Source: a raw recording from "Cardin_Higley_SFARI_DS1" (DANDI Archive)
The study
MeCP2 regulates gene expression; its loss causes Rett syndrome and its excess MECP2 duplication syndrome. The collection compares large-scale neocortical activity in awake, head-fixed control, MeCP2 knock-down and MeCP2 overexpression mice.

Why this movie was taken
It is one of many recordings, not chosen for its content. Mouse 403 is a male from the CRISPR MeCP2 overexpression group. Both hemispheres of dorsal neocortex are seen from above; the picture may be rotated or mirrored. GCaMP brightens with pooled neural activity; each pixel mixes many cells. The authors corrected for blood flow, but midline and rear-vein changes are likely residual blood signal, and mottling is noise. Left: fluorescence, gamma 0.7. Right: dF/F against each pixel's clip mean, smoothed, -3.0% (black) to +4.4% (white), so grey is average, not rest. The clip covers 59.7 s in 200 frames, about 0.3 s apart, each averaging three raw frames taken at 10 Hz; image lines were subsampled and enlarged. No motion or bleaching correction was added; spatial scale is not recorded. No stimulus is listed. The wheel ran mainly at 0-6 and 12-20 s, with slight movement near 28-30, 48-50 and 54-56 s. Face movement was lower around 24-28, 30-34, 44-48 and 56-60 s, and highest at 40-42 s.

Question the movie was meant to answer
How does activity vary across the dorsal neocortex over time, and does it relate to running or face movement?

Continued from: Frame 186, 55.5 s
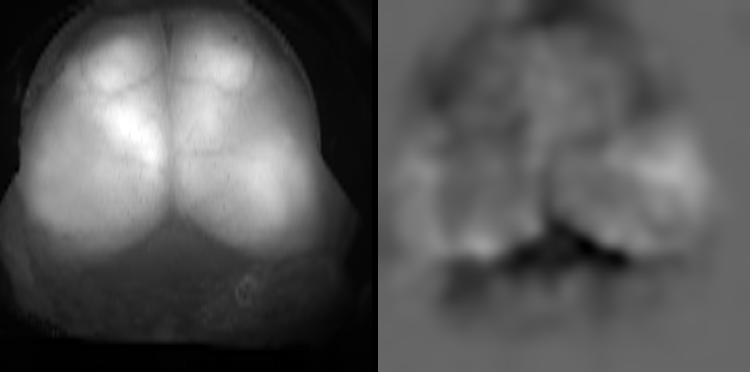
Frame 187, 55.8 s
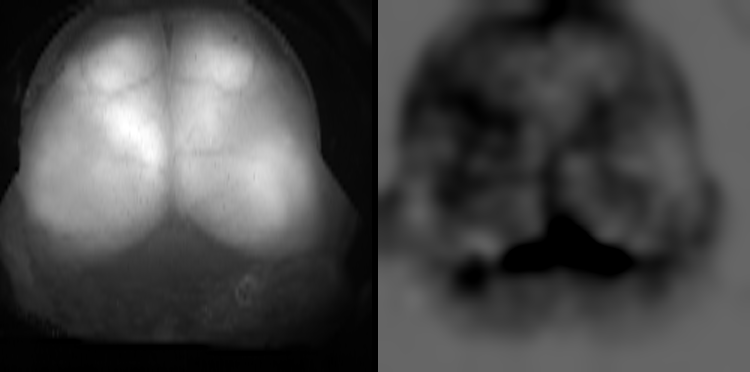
The cortex drops abruptly from its lateral surge into a widespread low as the slight wheel movement nears its end at about 56 s. Within 0.3 s, GCaMP falls by nearly 2% in central cortex to more than 2% below average, most deeply in motor and central somatosensory areas of one hemisphere and along the anterolateral frontal margins. The lateral area that dominated at 55.5 s is now close to average, so its activation was brief, as expected of a transient sensory or corticocortical volley. The listed wheel movements have all now been accompanied or followed by a low, again consistent with waning arousal and thalamocortical drive, although lows have come without movement too.

The rear veins darken to the bottom of the scale, and the frontal midline and outer lateral edges darken with them, so blood signal probably exaggerates the fall. The uneven motor and somatosensory patches, away from the large veins, suggest a real loss of activity as well.

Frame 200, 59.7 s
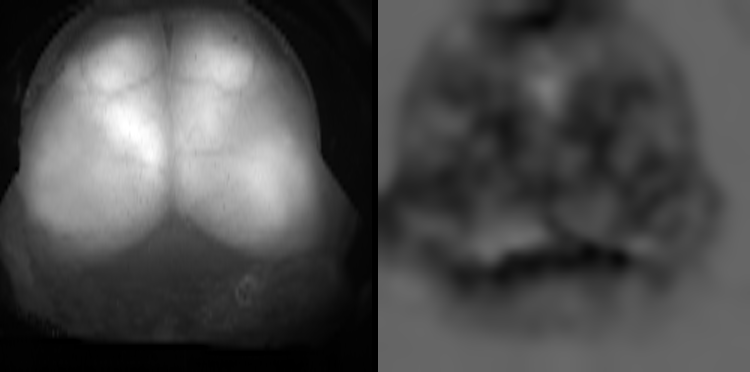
The cortex sinks into another frontal-weighted low while the wheel is still and the face is quiet, then partly recovers and sinks again. GCaMP falls slightly further in frontal and central motor/somatosensory areas of both hemispheres, reaching 2-3% below average at 57.0-57.6 s, while posterior, probably visual and retrosplenial, cortex stays about 1% below. Lulls of this form also occurred at 30.9-33.0 and 44-46.5 s, likewise during low face movement, so reduced motor and facial sensory drive with falling arousal is probable. The rear veins largely recover from their extreme darkening by 56.4 s, yet motor areas stay dim, so more of the fall at 55.8 s was probably neuronal than I suggested.

By 58.5 s lateral and posterior cortex is near average and central cortex about 1% below, but anterolateral frontal areas remain low. Lateral cortex of one hemisphere rises just above average at 59.1 s while central cortex is already falling, and by 59.4 s central cortex is again about 2.5% below average, little short of its earlier depth, before easing slightly by 59.7 s. No wheel movement accompanies this return, so internal fluctuations in arousal or recurrent activity are probable. Behaviour therefore biases this mouse's cortical state without fully setting it. The persistent frontal midline spot may be vascular.

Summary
Neurons across the dorsal cortex share thalamic, callosal and neuromodulatory input, so their pooled GCaMP signal can rise and fall together while regions keep their own patterns. As the first run slowed, activity fell widely to 6.6 s, recovered by 6.9-7.2 s without running, and fell again at about 8.7-10.8 s. Recovery preceded the second run, which brought a strong surge at 14.4 s, and another low accompanied its end at 20 s. Surges followed near 28, 29.7, 34, 41.4, 48 and 55 s; near 28 and 55 s they passed from central motor/somatosensory to lateral cortex, and at 48.6 s posterior cortex peaked last. Anterolateral frontal cortex activated while other areas quietened at 38-40, 42 and, more weakly, 23.4 and 51.6 s. Lows at 30.9-33.0, 44-46.5 and 56-57.6 s were instead frontal-weighted. Shifting arousal, motor drive and sensory feedback probably explain these states. Large rear-vein changes show that blood signal also contributes, most in posterior cortex, but a sideways brain shift does not: surface vessels stay in place.

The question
The movie answers partly. Activity clearly varies: posterior and central cortex is raised while anterolateral frontal cortex is low at 47.7 s, most cortex is slightly raised at 35.1 s, and a low returns at 59.4 s. Over 2-s windows, central and lateral cortex followed wheel speed (rank correlation about 0.7, or 0.5-0.6 after removing the slow decline of 1.3% over the clip) and face movement (0.5). Anterolateral frontal cortex followed face movement (0.5, 0.7 with the wheel still) but not the wheel (-0.1). In other mice lateral motor cortex is likewise uncoupled from pupil-linked arousal while medial sensorimotor cortex follows it (PMC11209646). The surge at 33.6 s came with a slight backward wheel movement and a quiet face. Yet activity also fell at 8.7 s without running, and widespread lows recur in another overexpressing mouse that never ran. The weaker wheel coupling of frontal than central cortex also appears in another clip from this mouse and in a knock-down mouse, less in a control. Few events, single animals and vascular contamination prevent causal conclusions, or any about MeCP2.

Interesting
Anterolateral frontal cortex activates against wider quiet at 38-40 and 51.6 s, the first before peak face movement, with the stronger side switching by 42 s. It may prepare orofacial actions. I am moderately sure of the pattern, less of its role; aligning many recordings to jaw, tongue and whisker video, then silencing these areas, would test it.

Surges pass from central to lateral cortex within about 0.3-0.6 s near 28 and 55 s, favouring one hemisphere, but are nearly simultaneous at 14.4 and 41.4 s. This could be motor activity followed by sensory feedback or corticocortical spread. Confidence is low to moderate, because the delay is one or two frames. Faster imaging, limb tracking and unilateral whisker trimming would help.

Lulls take at least two forms, sparing frontal margins (9.3, 35.7 s) or including them deeply (30.9-33.0, 44-46.5, 56-57.6 s); the second form fell each time in windows of low face movement. They may reflect different losses of arousal or motor drive. I am moderately sure they differ; clustering many lulls with pupil measurements and GCaMP-free controls would test this.

